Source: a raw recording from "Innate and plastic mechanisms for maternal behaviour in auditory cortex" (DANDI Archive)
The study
Mouse pups away from the nest emit ultrasonic distress calls, and virgin females can learn to retrieve them while co-housed with a mother and litter. The authors imaged calcium in excitatory or inhibitory neurons of the auditory cortex of female mice during playback of pure tones, pup calls and altered calls.

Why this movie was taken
It is one of many recordings made at successive stages of co-housing (naive baseline, 24 h later, first retrieval, 24 h after it). This one is mouse NV47 (C57BL/6), a virgin female, 24 h after she first retrieved pups. Pitch-shifted versions of a pup call were played; sound times are not stored, so brightness changes cannot be matched to sounds. Two-photon imaging in vivo, one grey panel: a calcium indicator (type not recorded) in inhibitory neurons; a cell brightens as calcium rises with firing. The clip is an excerpt (raw frames 46-279 of 980), 230 frames at about 3.9 per second, 0 to 58.62 s. A running mean of 5 frames (1.3 s) blurs fast events; fine flickering grain is photon noise. Contrast is fixed; motion and bleaching are not corrected, so shifts of the tissue can change brightness. Scale not recorded; picture may be rotated or mirrored.

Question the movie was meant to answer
Do inhibitory neurons in the auditory cortex change their calcium signal while pitch-shifted pup calls are played, and which cells, when and how strongly?

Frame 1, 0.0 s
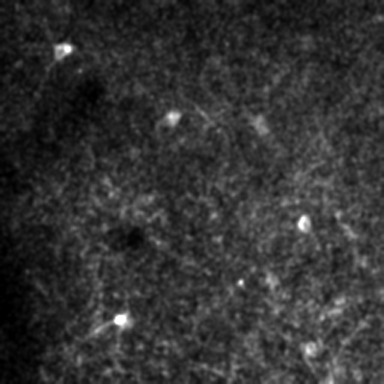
Inhibitory interneurons, the sparse GABA-releasing cells of the auditory cortex, are being filmed here in a virgin female that began retrieving pups a day earlier. In cortex generally, these cells receive excitation from thalamic and neighbouring pyramidal axons and release GABA back onto pyramidal cells and each other, setting how strongly and how selectively a sound drives the circuit. Firing opens voltage-gated calcium channels, so the indicator brightens within a fraction of a second and fades more slowly as calcium is pumped out. Pitch-shifted pup calls test whether these cells respond to a call's exact frequency or tolerate changes in it.

At the start, only a handful of cell bodies stand out, as expected for a minority population, within a faint mesh of labelled dendrites and axons. The brightest soma, near the vessel-like dark margin, sends out a clear dendrite. An oval soma across the field has a dimmer interior, suggesting indicator largely excluded from its nucleus, as in a healthy cell; other somata are fainter or partly out of focus. Dark patches are probably blood vessels or their shadows. A single frame cannot separate high calcium from strong indicator expression, and the clip opens in mid-recording, so this field may already be active rather than at rest.

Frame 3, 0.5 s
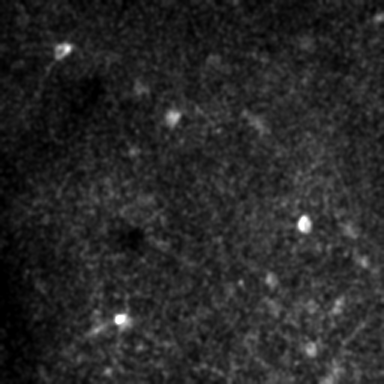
The dendrites and axons of these interneurons are probably losing calcium together, as the tail of activity that began before the clip. Across half a second the labelled neuropil dims by about a quarter, and the dendrite of the brightest soma, several fine processes and the interneuron near the top, beside a vessel-like patch, fade with it, while the brightest soma itself barely dims. Faint soma-like patches emerge elsewhere, including two flanking the cell in the upper middle of the field, but they gain little or no light themselves and stand out mainly because the mesh around them darkens. The cells keep their positions, so a brain movement is not needed to explain the change, though a small shift in depth cannot be excluded. Frames are averaged over 1.3 s, so an abrupt fall would look this gradual.

The oval soma behaves differently from its surroundings: it brightens steadily and its dim interior fills in. A burst of firing that loads the cytoplasm with calcium could do this, yet so could a section through cytoplasm above or below the nucleus. If the rise outlasts the general dimming, or decays smoothly while its neighbours stay still, activity becomes the better explanation.

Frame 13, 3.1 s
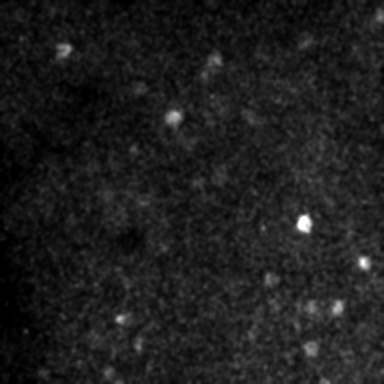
Several interneurons probably fire within about two seconds of one another while the general neuropil activity dies away. The neuropil is nearly level by 2 s, yet the soma first singled out as brightest keeps fading, to about half by 3.1 s, and its dendrite fades with it. A slow fall that outlasts the surrounding mesh fits calcium being pumped out of one cell, although slight movement could contribute.

The clearest rise is in the elongated soma below the oval cell: it brightens by 1.0 s, peaks around 1.5 to 2 s and has only partly faded by 3.1 s, while the faint soma beside it barely changes. That fits a calcium transient. A small soma on the far side of that faint neighbour peaks at about 1 s, the cell between the upper vessel-like patch and the upper-middle soma at about 1.5 s, and a pair of somata near the top edge at about 2 s. The interneuron nearer the tissue edge rises more slowly, to a peak near 2.6 s. Such staggered rises could reflect a shared drive reaching cells at different strengths, or cell bodies coming gradually into focus.

The oval soma stays clipped from about 1 s, which hides any further change.

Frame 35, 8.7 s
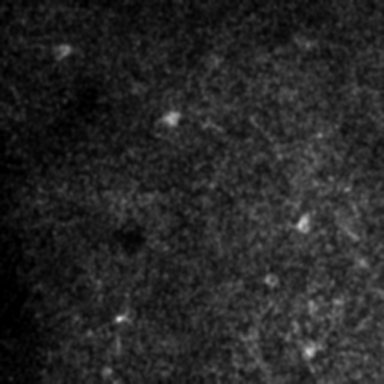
The oval interneuron is probably clearing calcium after a bout of firing. From 3.1 to 6.7 s it dims gradually from its clipped peak and its dim centre, probably the nucleus, shows again by 5.9 s, while the upper-middle soma and its lower-left neighbour hold their shape and brightness. That smooth decay beside steadier neighbours is the test set earlier, and it favours activity, though slight drift could contribute. The interneuron nearer the tissue edge drops quickly by 4.1 s, then fades more slowly, and the compact soma near the dark margin reaches its floor by about 4.6 s. The elongated soma stays bright until about 4.9 s and then fades beside its steady neighbour, so several cells clear calcium over different times.

From about 8.2 s a new field-wide activation begins. The neuropil brightens, dendrites become visible across the field, the lower soma regains its processes, and the compact soma doubles in brightness by 8.7 s. Calcium entering many labelled dendrites and axons at once fits this, because light is added while no cell body measurably loses any. It could be driven by sound or by arousal, which the movie alone cannot separate, and out-of-focus neurites add to the glow.

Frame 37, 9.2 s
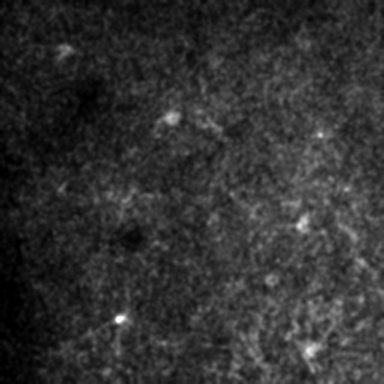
Calcium is probably rising together in many interneuron dendrites and axons, a field-wide activation rather than a move of the brain. Labelled processes brighten across the neuropil by about a third in half a second, and the large soma low in the field brightens along with its branches. The oval cell and its lower-left neighbour gain a little, while the upper-middle soma stays nearly constant, so cell bodies take part unequally. The ring of the lower-left neighbour blurs mainly because the mesh around it has brightened. No structure is measurably lost, as an exchange of planes would require. Frames are averaged over 1.3 s, so the true onset could be sharper.

The compact soma near the dark tissue margin responds most strongly, rising by nearly two thirds, with its thin process brightening too. Soma and dendrite of one cell brightening together is what firing should produce, because spikes also open calcium channels in nearby dendrites. Better focus could do the same, so the test is how the cell fades: a calcium signal should outlast the neuropil, whereas a brief focus change should end with it.

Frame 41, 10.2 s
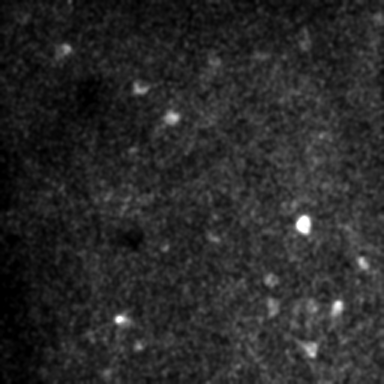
The field-wide activation passes its peak, and several interneuron cell bodies probably fire in its wake. Neuropil calcium peaks near 9.5 s, at about twice its earlier level, and has lost about half of that rise by 10.2 s. As it falls, the elongated soma, the interneuron nearer the tissue edge, the small soma beyond the faint companion and the cell flanking the upper-middle soma brighten. Their outlines appear while the mesh fades, but they gain light of their own, so this is more than better contrast.

The oval interneuron rises fastest, its dim notch filling until the signal clips at 10.2 s. A rise just after the neuropil peak could reflect a late or rebound discharge, since interneurons inhibit one another; refocusing off the nucleus could also fill the notch.

The compact soma near the tissue margin peaks near 9.7 s and has dimmed only slightly by 10.2 s, when the neuropil is already well down. That lag favours calcium in the cell over a brief change of focus. In mouse auditory cortex, sound drives several interneuron classes (PMC5876454), and sounds can also evoke brief whole-body twitches (PMC13326863), so the source of this activation remains open.

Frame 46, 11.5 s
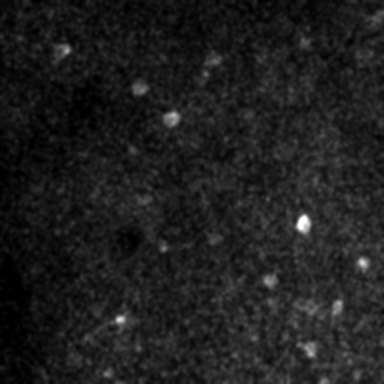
Several interneurons are probably clearing calcium after the activation, each at its own rate. The neuropil is nearly back to its floor by 11.5 s, and the elongated soma and the small soma beyond its faint companion fade steadily from 10.5 s, while that companion changes little. The cell flanking the upper-middle soma peaks near 10.5 s and then dims, its crescent becoming an even disc, so a slight depth change may accompany its decay.

The compact soma near the tissue margin has fallen by about a third from its peak yet remains well above its resting level, with its thin process still visible now that the mesh is dark. The cell has therefore stayed in focus while dimming, and it outlasts the neuropil, which is the pattern expected of calcium clearance rather than of a passing plane.

The oval interneuron stays clipped until about 11 s, then dims slightly, perhaps beginning another decay. The interneuron nearer the tissue edge brightens to about 11.3 s and then eases back, almost two seconds behind the neuropil. These staggered peaks are consistent with recurrent drive among cells, but they are too few and too blurred by averaging to establish an order of activation.

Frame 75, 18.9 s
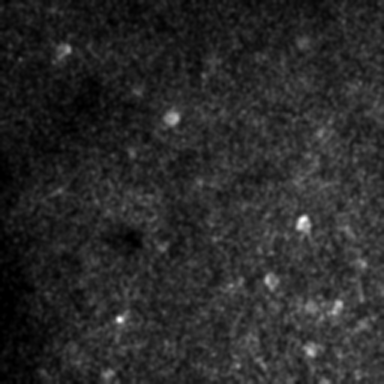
The oval interneuron probably fires again here, loading calcium and then clearing it. It dims from its clipped level until about 13.8 s, when its dim interior shows again, brightens by 15.4 s, saturates evenly at 16.4 s and fades through 17.7 to 18.9 s. The upper-middle soma follows the same course, rising by roughly half to a peak at 16.4 s, and the cell flanking it and the elongated soma also brighten then. The oval cell's lower-left neighbour rises only modestly, keeping its nuclear ring, and the interneuron nearer the tissue edge stays faint. Shared drive to a subset of interneurons is therefore likely, with the neuropil barely changing.

The compact soma near the tissue margin does not join in: it has decayed to its floor by about 14.8 s, some five seconds after its peak and long after the neuropil, as calcium clearance would.

By 18.9 s a second field-wide activation has begun. Neuropil and fine processes brighten, the oval cell shows a short dendrite, and the compact soma rises abruptly to about twice its floor. This repeats the earlier event about ten seconds later, with the same cell rising first, which is hard to attribute to random drift.

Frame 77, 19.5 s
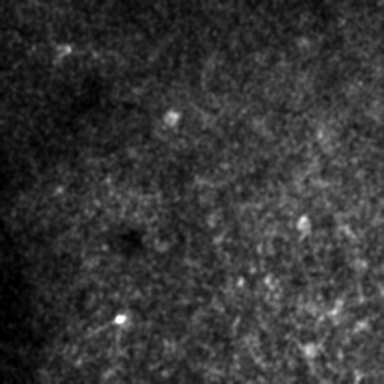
Calcium is probably rising again across many interneuron dendrites and axons, repeating the activation that peaked near 9.5 s. Neuropil and fine processes brighten across the field, the lower triangular soma lights up with its branches, and a process becomes clearer at the elongated soma. The oval cell's lower-left neighbour seems to break from a nuclear ring into scattered bright spots, but its own brightness hardly changes; neurites around it have brightened to match it and hide its outline, while a separate small spot sharpens beside it. A slight shift in depth may add to this.

The compact soma near the tissue margin again responds most strongly, brightening by almost half in half a second as its dendrites light up with it. The same soma and the same dendrites have now risen with the neuropil twice, about ten seconds apart. That repeatability suggests a common drive that recruits this cell reliably, and its saturated centre hides how strongly.

The oval interneuron dims further during the rise, against the trend of its surroundings. Calcium clearance from its last burst may simply continue, or newly active interneurons may be suppressing it.

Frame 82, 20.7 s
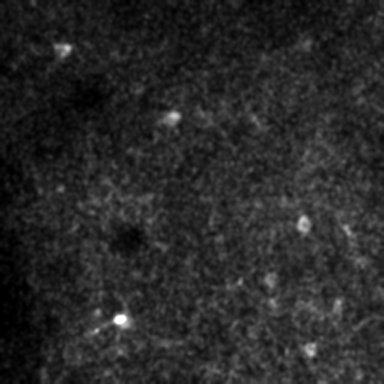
The neuropil activation ends while the compact soma near the tissue margin holds its calcium. Neuropil peaks near 19.7 s and has lost well over half of its rise by 20.7 s; the lower triangular soma's branches and the small spot beside the oval cell's lower-left neighbour fade with it. Over the same second the compact soma climbs to saturation and stays there, its dendrites bright and one bearing a bright spot. A focus change should have dimmed this cell in step with its surroundings, so sustained calcium after firing fits better.

The interneuron near the top, beside the upper vessel-like patch, also brightens, peaking at about 20.2 s, so a second cell probably joins with a short delay. The oval cell's lower-left neighbour regathers from scattered spots into a rounded soma at nearly the same brightness, because the mesh that obscured it has darkened. The elongated soma and its faint companion become distinct in the same way, without brightening.

The oval interneuron loses the process beneath it and shows its nuclear ring again, settling at a low level. It does not surge as it did just after the previous activation, so that rise was not an automatic consequence of the neuropil event.

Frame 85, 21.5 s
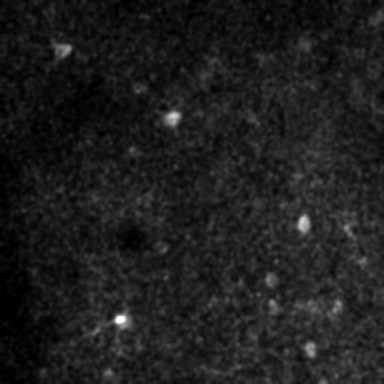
The compact soma near the tissue margin is probably clearing calcium slowly after its burst. By 21.5 s the neuropil is almost back to its floor, yet this soma has lost only about a tenth of its brightness. It loses the bright spot on its process by 21.0 s, and its branches and saturated core then shrink gradually. Thin dendrites, with little volume for their surface, generally clear calcium faster than a soma, so this order suits calcium clearance. Loss of focus alone would not leave the cell so bright among dark surroundings.

With the mesh dark again, faint somata show up: one with a ring-like outline beside the central vessel-like patch, and cells flanking the upper-middle soma. They gain little light themselves, so their appearance does not report firing. The upper-middle soma becomes rounder and slightly brighter.

The oval interneuron brightens modestly and its dim interior fills in by 21.5 s, without clearly clipping. A small calcium rise as any suppression lifts is possible, but a slight change in the section through its nucleus would look similar.

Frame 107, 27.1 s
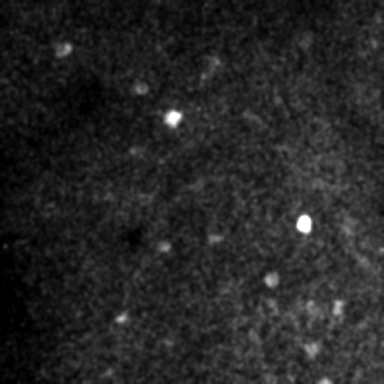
Several interneurons probably begin firing together at the end of this interval. Until 26.1 s the oval cell stays moderate with a paler interior; within a second it fills evenly and clips. Over that same second its lower-left neighbour brightens by almost half, the elongated soma by more than half, and the cell flanking the upper-middle soma and the soma beside the central vessel-like patch sharpen and brighten, while the neuropil rises too. The upper-middle soma had climbed more slowly since about 22 s and is also near clipping at 27.1 s. Light is gained across these cells with little lost elsewhere, so shared drive, such as arousal or a change in ongoing cortical activity, explains this better than a shift in plane, though slight movement may contribute. This onset falls only about seven seconds after the last neuropil peak, so it does not continue the ten-second spacing.

The compact soma near the tissue margin decays from its saturated level over about four seconds, reaching less than half by 25.3 s as its dendrite fades. That smooth fall in otherwise steady tissue fits calcium clearance. It brightens only slightly after 26 s, so it is not a main participant in the new activation.

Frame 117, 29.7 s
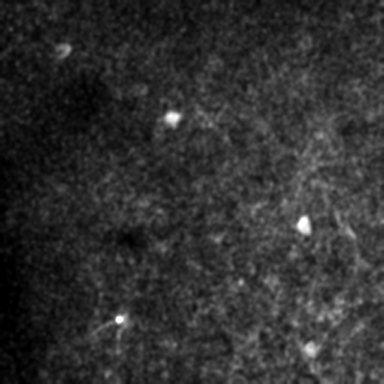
A shared activation of many interneurons peaks and subsides, and a different field-wide event follows. The oval and upper-middle cells stay clipped while the cell flanking the upper-middle soma, the somata beside the central vessel-like patch, the elongated soma and the small soma below the oval cell reach their peaks near 27.6 to 28.4 s, with the neuropil about a half above its floor. Nearly all the change is added light, so common firing fits better than an exchange of planes. By 29.2 s most of these somata have faded, each over about a second. The compact soma near the tissue margin does the opposite, fading to its floor while they peak, so it is not part of this group.

From about 29.2 s the neuropil rises again, dendrites and the small spot beside the oval cell's neighbour light up, and the compact soma jumps to more than twice its floor with two bright processes. This is the third such event, about ten seconds after the second, and it recruits the same cell.

The oval interneuron shrinks and shades along one side by 29.7 s, just as the neuropil rises. Calcium clearance or suppression by active neighbours could explain this, but the uneven shading also suggests slight movement.

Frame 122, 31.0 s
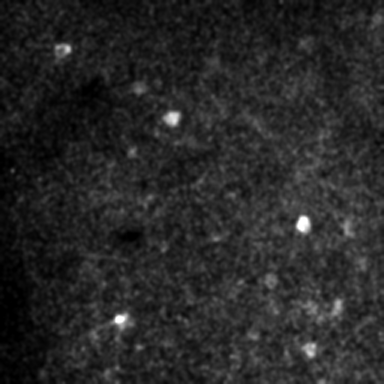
The third field-wide activation peaks near 29.9 s and dies away within about a second. A branching mesh beside the oval interneuron stays bright until 30.2 s, then fades as the lower triangular soma dims along with its branches. The cells flanking the upper-middle soma and the oval cell's ring-shaped lower-left neighbour become visible as the mesh darkens; the neighbour gains no light of its own.

The compact soma near the tissue margin again outlasts the neuropil: it peaks at about 30.2 s and is still close to that level at 31.0 s, after most of the neuropil rise has gone. This supports calcium held in a cell that has just fired. The interneuron beside the upper vessel-like patch also brightens briefly, peaking near 30.5 s, as it did after the previous event, and shows a rim around a dim centre, probably its nucleus.

The oval interneuron dips at 30.2 s and nearly regains its level by 31.0 s. Brief inhibition from the interneurons that are active then could lower its calcium, but so fast a fall and recovery, with shading on one side, may instead be slight tissue movement. The upper-middle soma keeps dimming slowly, with no rise at this event.

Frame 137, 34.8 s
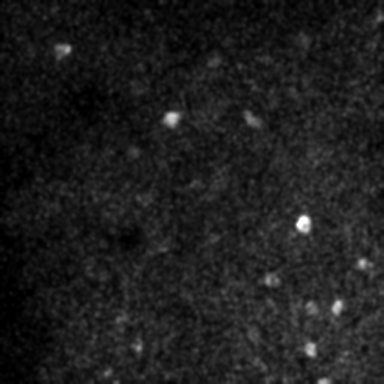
The compact soma near the tissue margin probably clears the calcium from its latest burst over nearly four seconds. It loses its saturated core by about 32 s and almost vanishes by 34.3 to 34.8 s, in the same slow, smooth way as after the previous activation, while the neuropil is already close to its floor. A similar decay after each event is what calcium clearance predicts; defocus would not be expected to follow the same course each time.

The elongated soma below the oval interneuron is the best candidate for new firing. It brightens to a peak near 33.5 s, by about half, and then eases back, while its faint companion changes little. The oval interneuron clips again and the lowest soma brightens at about the same time, so some drive may be shared, though the elongated cell could also have crossed its own best focus.

An elongated cell body emerges beyond the upper-middle soma from about 33.5 s, and a small soma below the compact one brightens by 34.8 s; their slow appearance could be firing or drift. The oval interneuron shows a dim notch by 34.8 s, either early clearance or its nucleus entering the section. The upper-middle soma stays nearly steady, so these changes are not population-wide.

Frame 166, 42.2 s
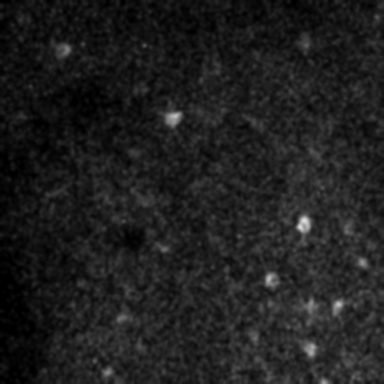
A weaker field-wide activation occurs near 40 s, between decays of individual interneurons. The neuropil starts to rise at about 38.9 s, peaks near 39.9 s at only about 1.3 times its floor and is gone by about 41.5 s, and the compact soma near the tissue margin nearly doubles from its floor at 40.4 s and fades slowly. It follows the 29.9 s event by ten seconds and recruits the same cell, but far less strongly, so whatever drives these events varied in effect.

The oval interneuron is near clipping at 37.4 s, dims through 39.4 s while its ring-shaped lower-left neighbour continues a slow rise that peaks at 39.9 s, reaches its lowest point near 41.2 s and partly recovers by 42.2 s. Opposite courses in two adjacent cells favour calcium clearance, or suppression, in the oval cell over a shared loss of focus.

The elongated soma brightens a second time near 35.3 s before fading, so its activity came in at least two bouts. The interneuron nearer the tissue edge brightens to a peak near 37 s as the elongated soma fades, a likely brief burst. The elongated cell body beyond the upper-middle soma fades away by about 39.7 s, which may be drift or a fall in calcium.

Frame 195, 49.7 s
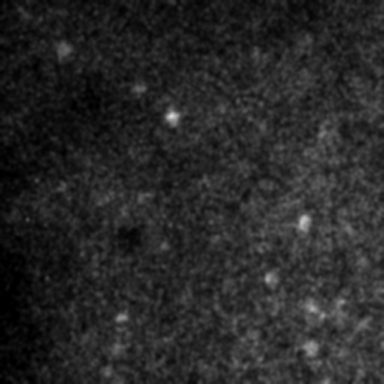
Several interneurons probably share a small calcium rise near 45 s. The oval cell shows a dim centre at 43.5 s, fills and reaches its brightest level at about 45 s, then shades again by 46.1 to 47.1 s. Its lower-left neighbour rises and falls over the same seconds by about a quarter, a fraction similar to the oval cell's, the upper-middle soma brightens by a comparable amount, and the cell flanking the upper-middle soma appears. The elongated soma's faint companion gains a compact outline as it brightens from 43.5 s and stays up, so it keeps a different course, and the interneuron nearer the tissue edge fades throughout. Shared drive to part of the population is plausible, though a small shift in section could contribute.

The upper-middle soma peaks again near 47.6 s, on its own.

From about 48.9 s another field-wide activation begins. Neuropil brightens by about a third by 49.7 s, the elongated soma, its companion and the oval cell's neighbour are blurred by the brighter neurites around them, and the compact soma near the dark tissue margin starts to rise. The onset comes ten seconds after the 40 s event began. The oval and upper-middle cells dim as it starts, as the oval cell has at earlier events.

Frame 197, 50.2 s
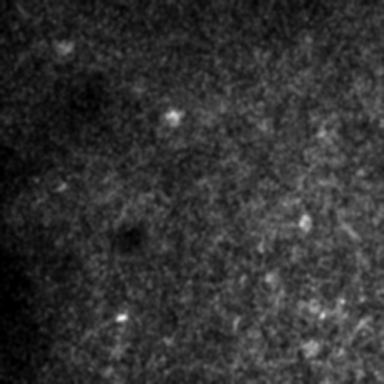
A field-wide activation of interneuron dendrites and axons builds toward its peak. Over half a second the neuropil brightens further and a dendrite beyond the oval cell sharpens in steps, while the compact soma near the tissue margin rises by about half as its fine processes light up, not yet saturating. The oval cell's lower-left neighbour loses its outline in the bright mesh but keeps its own brightness. The elongated soma resolves into a small ring with a separate bright spot beside it. The brain also begins to slide sideways slightly, so some of these changes in shape, including the oval interneuron's paler centre, may come from movement.

Earlier activations peaked near 9.5, 19.7, 29.9 and 39.9 s, a spacing of about 10.2 s that is too regular for spontaneous body movement. In pitch-shifted-call recordings from two other mice, and in this mouse during calls altered in tempo, field-wide brightening recurs at the same spacing and at the same point of the recording's frame cycle. The clock is therefore probably the experiment's own, most simply the playback of sounds. A sound could drive these neurites directly or by evoking a twitch, as tones can in mice (PMC13326863), which may explain the sliding.

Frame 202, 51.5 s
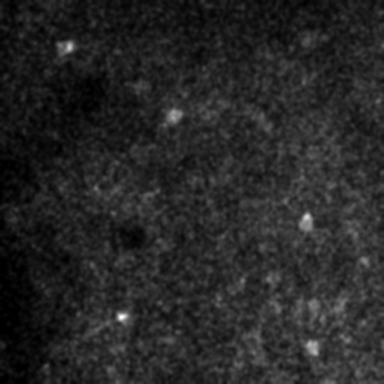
The field-wide activation peaks and begins to fade while the brain is displaced sideways by a small fraction of a cell's width. The neuropil and the dendrite beyond the oval cell are brightest near 50.4 to 50.7 s and then fade, and the bright spot beside the elongated soma's ring disappears by 51.5 s. As the mesh darkens, the lowest soma gathers into a compact outline and the cell beside the upper vessel-like patch sharpens. Falling neurite calcium explains most of this, and the sideways shift could explain some of the changes in outline.

The compact soma near the tissue margin peaks at about 50.7 s, when its core saturates over a small area, and has lost about a fifth by 51.5 s, less than the neuropil has. Its process is clearest near 50.7 to 50.9 s before fading. The response resembles the earlier ones but is smaller.

The oval interneuron dims to its lowest level of this event by about 51.2 to 51.5 s, with its upper end left brightest. A trough close to each activation suggests that it is inhibited when other interneurons are active, but movement clouds this example. Its lower-left neighbour stays a faint, broken patch, and the upper-middle soma becomes rounder and dimmer.

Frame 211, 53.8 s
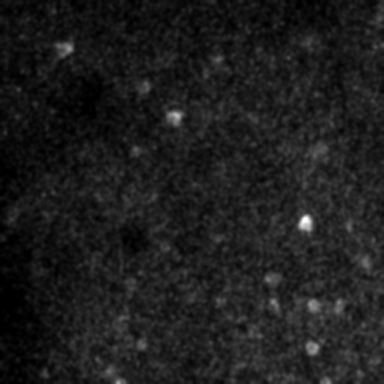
The compact soma near the tissue margin clears its calcium as the interneurons around it return to their own activity. It loses its saturated core and most of its process between 51.5 and 52.2 s and is close to its floor by 53.2 s, sooner than after the stronger events near 20 and 30 s. A smaller burst would end sooner, since less calcium has to be pumped out, and clearance would dim the dendrite along with the soma. The brain is still displaced sideways, so part of the fading may be movement.

The oval interneuron brightens from its upper end downward, rising by about half from its trough to near clipping by 53.8 s. It gains far more than its neighbour, so firing probably contributes, and a rise after such a trough has also followed some earlier activations, which may be release from inhibition.

The oval cell's lower-left neighbour regathers from a broken patch into a soma without brightening, and the elongated soma becomes a clear oval near 53 s, also with little gain. Its companion rounds up and brightens by 53.8 s, and faint somata appear on both sides of the upper-middle cell. Mostly these outlines return because the mesh is dark. The upper-middle soma becomes crescent-shaped without a clear rise.

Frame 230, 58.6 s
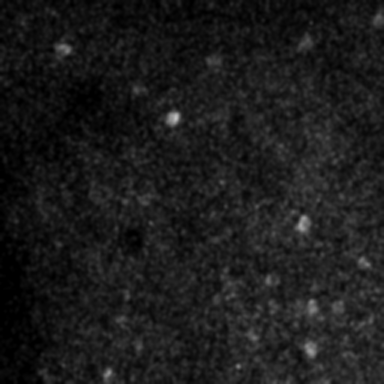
The interneuron nearer the tissue edge gives one of the better candidates for a calcium transient, though the brain is also settling back from its sideways displacement. It goes from faint at 53.8 s to clipped at 55.3 s, then fades over about three seconds, the fast rise and slower decay expected of a firing burst. It is not alone: the elongated soma rises by about a third, the small soma beyond the elongated cell's companion, another small soma below the compact one and a pair near the top all peak near 55 s, and a fine process appears. The companion itself and the oval cell's lower-left neighbour change little. Shared drive to a subset of cells is likely, but a shift of section cannot be excluded while the tissue is moving. The compact soma stays at its floor and the neuropil does not rise, so this is unlike the ten-second activations.

The oval interneuron stays near clipping to 55.3 s, shows a dim centre at 56.3 s, then fades throughout. The ring suggests its nucleus entering the section, but continued dimming of the rim, while the upper-middle soma becomes rounder and slightly brighter, fits calcium clearance as well.

This cluster of rises falls about halfway through the ten-second cycle, so it is a weaker candidate for a response tied to playback.

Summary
Inhibitory interneurons in auditory cortex release GABA that controls how strongly sounds drive the local circuit; their firing admits calcium and brightens the indicator. Here the labelled dendrites and axons brighten across the field near 9.5, 19.7, 29.9, 39.9 and 50.4 s, about 10.2 s apart, and each event fades within one to two seconds. They reach almost twice their resting level in three events, and about 1.3 times it near 40 s. Light is added almost everywhere and hardly any structure is lost, so calcium explains these events better than a change of depth. The compact soma near the tissue margin and its dendrites rise each time, strongly except near 40 s, and after the strong events stay bright longer than the neuropil, as calcium clearance predicts.

Other interneurons follow different schedules. The oval cell is high around 1-3, 10, 16.4, 27-29, 33 and 54-55 s, and is low or falling near each field-wide event. Subsets of cells brighten together off this cycle near 16, 28, 45 and 55 s. The brain visibly slides sideways only from about 50 to 56 s.

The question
The movie answers partly. Interneurons do change their calcium signal, and the regular events are probably tied to the calls. Their 10.2 s spacing, and the same position in the frame cycle, recur in pitch-shifted-call recordings from two other mice and in tempo-altered calls in this mouse; the two prototypical-call recordings checked did not show that spacing. The compact soma is the best candidate for a sound-locked response: it rises within about a second, then takes one to three seconds to fall halfway. The oval, edge and elongated cells change as much, but mostly off the cycle. Strength cannot be measured where signals clip. Without sound times, latency and pitch preference cannot be assigned, and movement evoked by sound remains an alternative to hearing itself.

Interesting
First, the clocked activation of the whole neuropil suggests that the calls recruit many interneuron neurites at once. Sound drives several interneuron classes in mouse auditory cortex (PMC5876454), but sounds also evoke whole-body twitches (PMC13326863). I am confident of the clock and moderately confident of the link to playback; sound triggers with face and body video would test it.

Second, the compact soma and neuropil answer weakly near 40 s. If each event was a different pitch-shifted call, this could be tuning to pitch; it could equally be adaptation or a change of state. Confidence is low, because each event is seen once; averaging repeats by call pitch would tell.

Third, the oval interneuron is near a trough at each clocked event and often rises afterwards. It may be inhibited by the interneurons the calls activate, as expected when interneurons inhibit one another. Confidence is low, since it also dips at other times and slight movement could shade it; subtype labelling and imaging with a calcium-insensitive marker would separate these.

